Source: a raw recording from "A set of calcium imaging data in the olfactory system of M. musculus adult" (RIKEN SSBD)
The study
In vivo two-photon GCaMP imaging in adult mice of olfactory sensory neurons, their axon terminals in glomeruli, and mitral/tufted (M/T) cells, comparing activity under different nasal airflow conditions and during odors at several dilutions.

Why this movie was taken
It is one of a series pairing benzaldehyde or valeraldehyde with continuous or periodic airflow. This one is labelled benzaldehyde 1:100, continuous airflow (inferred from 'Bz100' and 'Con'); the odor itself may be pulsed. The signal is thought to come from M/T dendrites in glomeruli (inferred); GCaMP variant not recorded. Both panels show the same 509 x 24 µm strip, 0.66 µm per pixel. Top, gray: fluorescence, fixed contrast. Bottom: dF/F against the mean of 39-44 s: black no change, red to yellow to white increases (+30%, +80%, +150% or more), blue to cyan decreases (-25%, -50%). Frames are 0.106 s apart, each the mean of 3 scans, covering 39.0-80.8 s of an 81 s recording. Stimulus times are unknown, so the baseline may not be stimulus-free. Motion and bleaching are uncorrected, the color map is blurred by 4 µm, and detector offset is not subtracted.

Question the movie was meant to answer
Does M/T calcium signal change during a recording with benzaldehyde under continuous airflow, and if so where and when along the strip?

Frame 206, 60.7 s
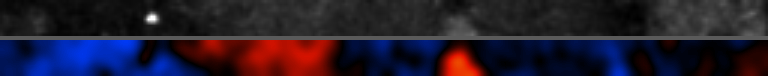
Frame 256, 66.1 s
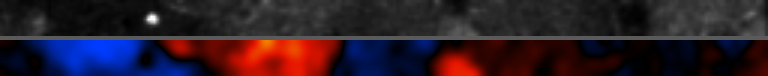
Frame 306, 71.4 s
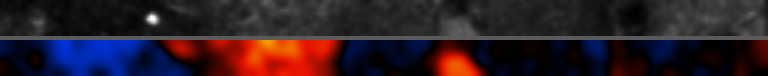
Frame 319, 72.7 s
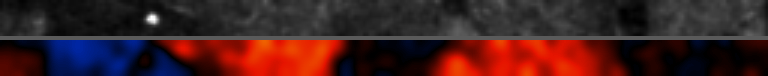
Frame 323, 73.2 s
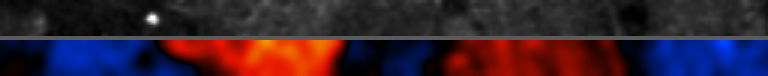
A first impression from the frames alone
Excitation nearly collapses after the bursts, then renews itself for about 20 s and outlasts the probable airflow stop. Seen: after the last paced burst the second territory falls to about 6-8% at 61.1 s, recovers to irregular swings of about 13-45%, and is still strong at 80.8 s. Clearing GCaMP cannot rise again. Its excitation also continues after 72.7 s, when the end region loses signal. Earlier comparison: valeraldehyde leaves it much nearer rest. Inference: odor retained in mucus, a metabolite formed there (benzaldehyde can be oxidized or reduced by nasal enzymes), or self-sustained external tufted cell activity. A dip followed by a slow return fits a delayed second ligand better than simple washout, but rebound from inhibition would look similar.

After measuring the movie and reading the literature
Smell response fades, then returns without the odor
In one imaged strip of a mouse olfactory bulb, a patch stayed active for about 20 seconds after benzaldehyde pulses in 4 of 4 recordings but not after valeraldehyde in 2 of 2, and in the 2 recordings with steady airflow it clearly fell close to rest and then grew active again before airflow appeared to stop.

The tests that would identify the cause (sensory-axon imaging, clean air, metabolites, enzyme block) are missing and cannot be run here. What follows separates what was counted from what is inferred.

Seen. One M/T territory remains active to the end of the recording in 4 of 4 benzaldehyde movies (+0.23 to +0.35 at 74-80.8 s) and 0 of 2 valeraldehyde movies (-0.05, -0.04). Valeraldehyde is no weaker: it excites this territory about 2.5 times more. In the main movie activity falls to +0.07 at 61.1 s, then climbs to about +0.30 by 68-72 s, at +0.011/s with an interval excluding zero. Clear renewal occurs in 2 of 2 continuous-airflow movies. In the 2 periodic movies the pre-stop slope is positive but resembles the upward drift of T3 and the end region, so I do not count it.

Could processing make this? Three-scan averaging, blur and baseline choice cannot create an odor-specific ten-second rise. The gray panel agrees, and motion regression leaves the slopes. Axial drift is not measured directly, but T1 and T3 stay at or below rest while T2 is raised. Absolute percentages remain uncertain because of detector offset.

Airflow appears to stop near 72.7 s, inferred from loss of sniff modulation in the end region. T2 outlasts it in 4 of 4, but its direction of change varies: up in 2 periodic movies, flat in 1, down in 1. Other territories rise then even after valeraldehyde, so part of the late rise may be a general airflow effect.

Untested: mechanism. In 74 and 75 sniffs continue yet T2 sniff-locking does not exceed its pre-odor level, so the after-activity is tonic. Benzaldehyde held in mucus, acting on a glomerulus recovering from adaptation or inhibition, is my leading account (0.4). Bulb-generated after-activity (0.3) and a nasal metabolite (0.2) remain. The first reader's claim that dip-and-return favours a second ligand is not supported, because recovery from adaptation looks the same.

The nearest opened paper, PMC13066794, reports odor-specific post-odor activity in mouse M/T glomeruli, described as inverted relative to ON. PMC13684750 reports weakly modulated metabolite responses delayed by fractions of a second. What is left as new is same-territory renewal in two trials and persistence past the airflow stop in four, in apparently one field. The source paper was unavailable, and Figure 8 may already plot this. Interest is moderate: a repeatable odor-specific example of a known kind, with an open cause.

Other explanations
1. Bulb-generated after-activity or rebound, about 0.3. For: published odor-specific post-odor activity in M/T glomeruli (PMC13066794); the signal is tonic. Against: stronger valeraldehyde drive gives none (2/2); that paper describes inverted OFF patterns, whereas here the same territory stays on (map r 0.80-0.86).
2. Nasal metabolite, about 0.2. For: odor specificity, slow return, little sniff modulation (PMC13684750). Against: its delays are about 50-200 ms; valeraldehyde is an aldehyde too and gives none; a dip then return is equally expected from adaptation.
3. Release when airflow stops: likely contributes after 72.7 s in 74/75, where T2 goes from +0.16-0.17 to +0.34-0.35. T4 and T1 also rise then after valeraldehyde. It cannot explain 61-72 s in 72/73, and T2 falls at that time with valeraldehyde.
4. Shared slow background recovery: T3 and the end region drift up at 0.005-0.007/s in all 4 benzaldehyde movies. It may explain the small pre-stop slopes in 74/75 and up to about half of those in 72/73, but not the high level.
5. Slow GCaMP clearance: rejected for 72/73, where the signal rises again.
6. Motion, focus, bleaching or display: under 0.03 for the odor difference.
7. A second unlabelled stimulus at 67-72 s: about 0.05 for T2. T4 bursts strongly then in 74/75 (0.41-0.43), but T2 recovery in 72/73 begins at about 61 s.

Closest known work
Nearest: PMC13066794 (opened, passages), Conserved post-odor dynamics in mice and locusts. Same: odor-specific activity in mouse M/T glomerular dendrites for seconds after odor. Differs: OFF patterns are described as inverted relative to ON. Left as new: renewal in the same territory after a near-collapse (2/2 continuous-airflow movies) and persistence past an inferred airflow stop (4/4); neither appeared in the passages read.
PMC13684750 (opened, passages), Rapid nasal metabolism. Same: delayed, weakly sniff-modulated metabolite responses, including to aldehydes, in OSNs and M/T dendrites. Differs: lags of tens to hundreds of ms; the word benzaldehyde gave no match.
PMC8059884 (opened, passages). Same: prolonged glutamate increases returning slowly after offset, and tonic unmodulated signals. Differs: no renewal described.
PMC8474650 (opened, passages). Same: M/T adaptation over seconds. Differs: repeated pulses, no spontaneous renewal in those passages.
PMC4672005 (opened, passages): M/T intensity and adaptation coding; cites Patterson et al. 2013 on odor afterimages.
PMC3761593 (Patterson) and PMC6634629 (enzyme conversion, recalled): not in the open collection, leads only.
PMC10039900: abstract in search only, human aldehyde-metabolizing enzymes, no glomerular recording.

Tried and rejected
Rejected as causes: slow indicator decay (72/73); in-plane motion (1 s mean landmark shift at most 0.77-1.33 px in five movies and 2.13 px in 75; a 2 px shift changes T2 by at most 1.2% in gray dF/F; slopes survive motion regressors). Axial drift has no direct measure. Frame duplication and saturation.
Could the processing make it? Three-scan averaging (0.106 s) cannot create a 10 s rise. The 4 um blur is small against the roughly 60 um territory, and the less-smoothed gray panel gives the same sign in 6/6 movies. The fixed 39-44 s baseline sets zero and the unsubtracted offset scales size, but neither makes a slope. The excerpt starts at 39 s and ends at 80.8 s, so earlier history and the eventual end are unseen.
Against my reading: periodic-airflow renewal is weak (74 early 61-63 s +0.146, late +0.170, which includes clearing signal); T3 and end drift upward too; T2 in 72 falls after the stop; neighbouring quarters also covary in baseline (r 0.90), so covariance is not evidence of real swings; fine timing hardly repeats between 72 and 73 (r 0.39); the dip minimum is a selected point.
Correction to my first version: its 4/4 dip-and-rise wording was too wide, its 0.8 px landmark figure came from window means of 73 only, and its statement that T2 rises at the stop holds for 2 of 4.

